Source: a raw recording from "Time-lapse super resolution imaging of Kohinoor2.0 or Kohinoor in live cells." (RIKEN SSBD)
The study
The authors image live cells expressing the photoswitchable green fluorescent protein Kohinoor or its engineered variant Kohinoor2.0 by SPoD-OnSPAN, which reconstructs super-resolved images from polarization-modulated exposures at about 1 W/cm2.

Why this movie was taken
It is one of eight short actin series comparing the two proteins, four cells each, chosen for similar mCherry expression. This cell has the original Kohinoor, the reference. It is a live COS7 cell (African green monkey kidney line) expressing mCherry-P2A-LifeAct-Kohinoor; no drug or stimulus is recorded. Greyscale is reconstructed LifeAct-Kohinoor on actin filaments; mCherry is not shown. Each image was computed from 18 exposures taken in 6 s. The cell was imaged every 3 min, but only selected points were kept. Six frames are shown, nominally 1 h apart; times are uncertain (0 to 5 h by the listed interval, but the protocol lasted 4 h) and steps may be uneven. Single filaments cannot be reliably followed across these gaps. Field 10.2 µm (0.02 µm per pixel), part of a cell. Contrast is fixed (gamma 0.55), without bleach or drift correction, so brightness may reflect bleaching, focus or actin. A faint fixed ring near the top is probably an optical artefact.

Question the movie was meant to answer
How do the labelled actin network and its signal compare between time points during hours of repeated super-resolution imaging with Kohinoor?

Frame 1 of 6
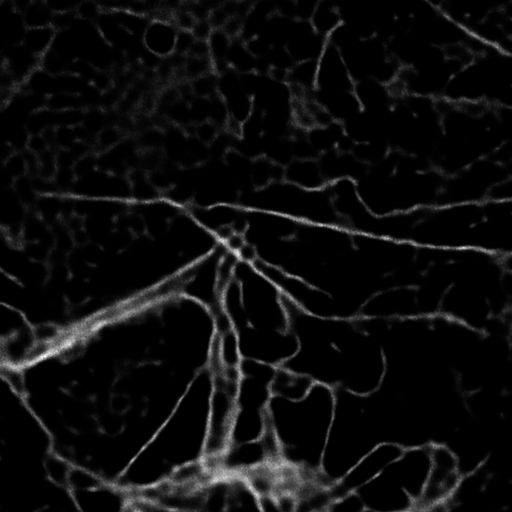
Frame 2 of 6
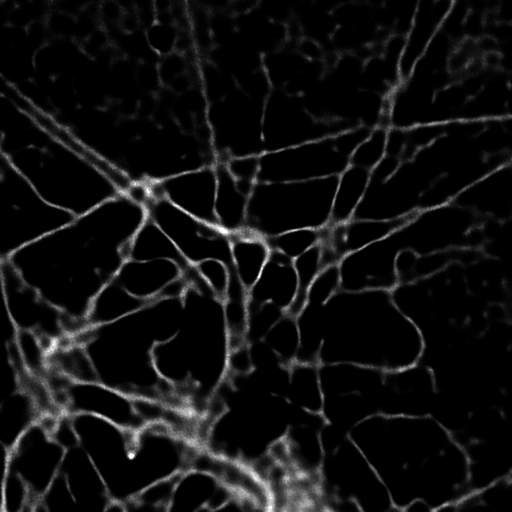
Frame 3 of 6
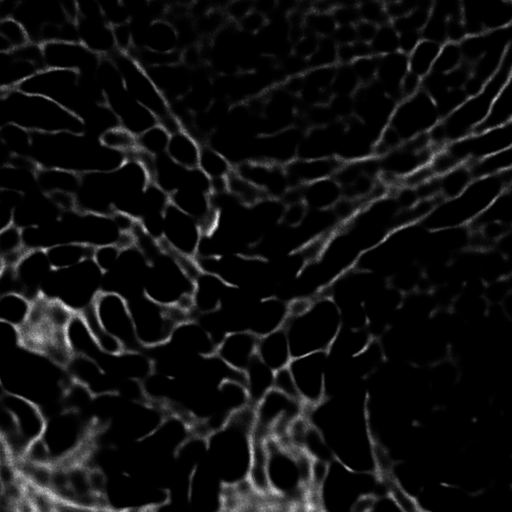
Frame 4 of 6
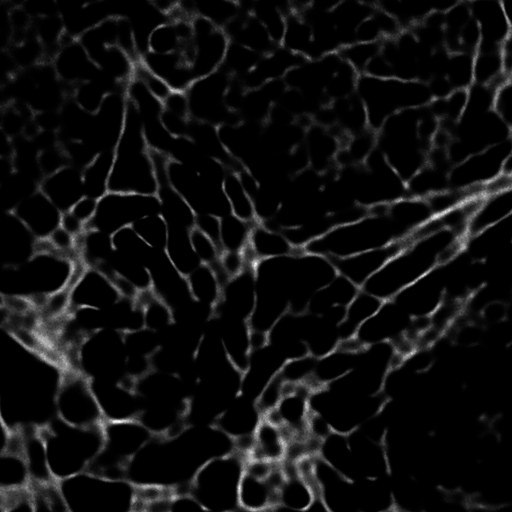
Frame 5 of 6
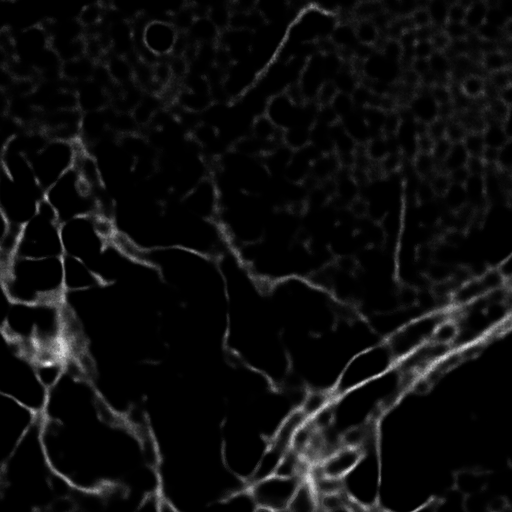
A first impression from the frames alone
The side patch may occupy a node site that already existed in frames 1 and 2. Seen: the compact patch noted from frame 3 lies close to the bright outer end of the thick bundle in frame 1 and to the bright multi-strand node in frame 2. It then appears as a compact patch (3), a broader patch with a straight edge (4), a bright patch with radiating strands (5), and an open looped bundle (6). The notes start this patch at frame 3. Inference: a lasting anchor or nucleation site (adhesion, membrane-tethered hub) could hold actin while its architecture changes from bundle end to node to patch to loops. With the lower patch, this would give the field two semi-fixed points between which the network is rebuilt.

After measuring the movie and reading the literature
One spot gathers actin in five successive images
In one of six living monkey kidney cells examined, a dense concentration of the actin skeleton lies within about 0.3 micrometres of one point in five of six images nominally an hour apart, although its form changes from bundle to node to patch; what holds it there, if anything does, is untested.

Two tests the idea needs cannot be run here: following the site through the missing 3 min images, and marking adhesions or actin nucleators. Continuity and cause are therefore untested.

Actin filaments usually turn over much faster than an hour (established knowledge), so a place that stays actin-rich suggests slow large-scale organisation or something holding the place. The first reader proposed that a side patch, noted from frame 3, sits where a bundle end lay in frame 1 and a node in frame 2.

The position does recur, in five of six frames of one of six cells. Density peaks in frames 1-5 lie within 0.3 um of one point. Because the site was chosen by eye, I searched the whole field under randomisation. Shifted peaks never gave a five-frame run (0 of 300), and peaks redrawn from the coarse brightness layout rarely did (P 0-0.010). All 24 analysis settings found the same point. Using only frames 3-5 to define it, frame 1 matches at chance about 0.04 and frame 2 at 0.01-0.03.

Much speaks against the fuller description. In frame 1 the site is mid-bundle, not an end or node. Frame 2 is a node, but with an ordinary strand count. In frame 6 intensity at the point falls about eightfold and the looped bundle lies about 0.75 um away, although a point 0.4 um off stays fairly bright in all six frames, so slow displacement is possible. The lower patch's peaks wander 1-2 um. Peaks in this movie generally do not recur two frames later (1 of 32).

No other cell of five has a five-frame run; Kohinoor2.0 cell 1 has four of five frames, borderline, and four cells are at chance. This is not a general rule.

A camera or illumination fault is unlikely, since the same pixels are ordinary in other cells. Reconstruction could alter fine mesh but hardly place a bright mass repeatedly at one point. Excerpting is the real weakness: separate structures could look like one lasting site. Drift cannot be corrected.

My inference is a regional actin-rich domain that persisted or was refilled. Neighbouring frames share coarse layout, and frame-to-frame persistence could produce this without an anchor.

The source paper, PMC8350982, compares the two proteins; passages read do not mention recurrent sites, though Fig. 5a probably displays this series. The nearest opened precedent is podosome clusters, where lasting integrin arrays host returning actin cores (PMC4179490). What is left as new is one nominally hours-long recurrence in a COS7 cell, found with a limited literature search. It is a modest lead.

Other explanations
1. Lasting molecular anchor or nucleation site, about 17%. For: five-frame recurrence through changing architecture. Against: frame 1 is a bundle passing through; frame 6 is nearly empty at the point; 0 of 5 other cells show five frames; no marker.

2. Coincidental overlap of unrelated structures, about 17%, mainly for frame 1. For: frame 1 alone has chance about 0.04; picked after the fact; one full run in six cells. Against: P 0-0.010 in whole-field nulls.

3. Organelle, membrane fold, cell-edge geometry or focus change concentrating signal there, about 5%. Untestable in one reconstructed channel.

4. Camera, illumination or reconstruction artefact, about 1%. The position is ordinary in five other cells (percentile 0.03-0.98), shapes differ, and it empties in frame 6.

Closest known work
Nearest: PMC4179490 (opened, passages). In dendritic-cell podosome clusters, long-lived beta2 integrin arrays host repeated actin-core formation; about 17% of sites see cores return to the same location. Same: actin recurring at one place. Differs: podosomes, minutes, integrin labelled, different cells. Left as new here: only a nominally hours-long positional recurrence in one COS7 cell, with no scaffold shown.

PMC5708734 (opened, passages): cortical actin clusters act as mesh nodes in NRK cells, but are sub-micron, mobile, and filmed for 50 s.

PMC5316839 (opened, passages): Arp2/3-driven vortex-star-aster transitions in HeLa cortex; no hours-long fixed site found in those passages.

PMC5070803 (opened, passages): DAAM1 nodal complexes suggested to seed recovery after latrunculin; drug treated, formin labelled.

PMC3312244 (opened, passages): review of actin at focal adhesions.

PMC8610420 (not opened; abstract opening only): long-lived stress fibres with stationary adhesions in Drosophila.

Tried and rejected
Camera or illumination hot spot: rejected. Saturation or repeated frames: rejected; at most 0.02% of pixels at or above 250, shapes differ. Reconstruction and excerpting: polarization reconstruction of 18 exposures over 6 s could alter fine mesh and strand counts, but is unlikely to place a 0.5-1 um bright mass at one point in five separate images and not in other cells; excerpting to six frames could make different structures look like one lasting site, and this cannot be excluded. Contrast is fixed; projection is not described, so height overlap is untested. Dense lower-left layout alone: not sufficient. Node geometry as a distinguishing feature: not supported. Rigid drift carrying both patches: not supported but drift is unmeasurable. Detector check: the run test also finds a persisting node visible by eye in Kohinoor2 cell 1. A check failed on a syntax error and was rerun as a check.

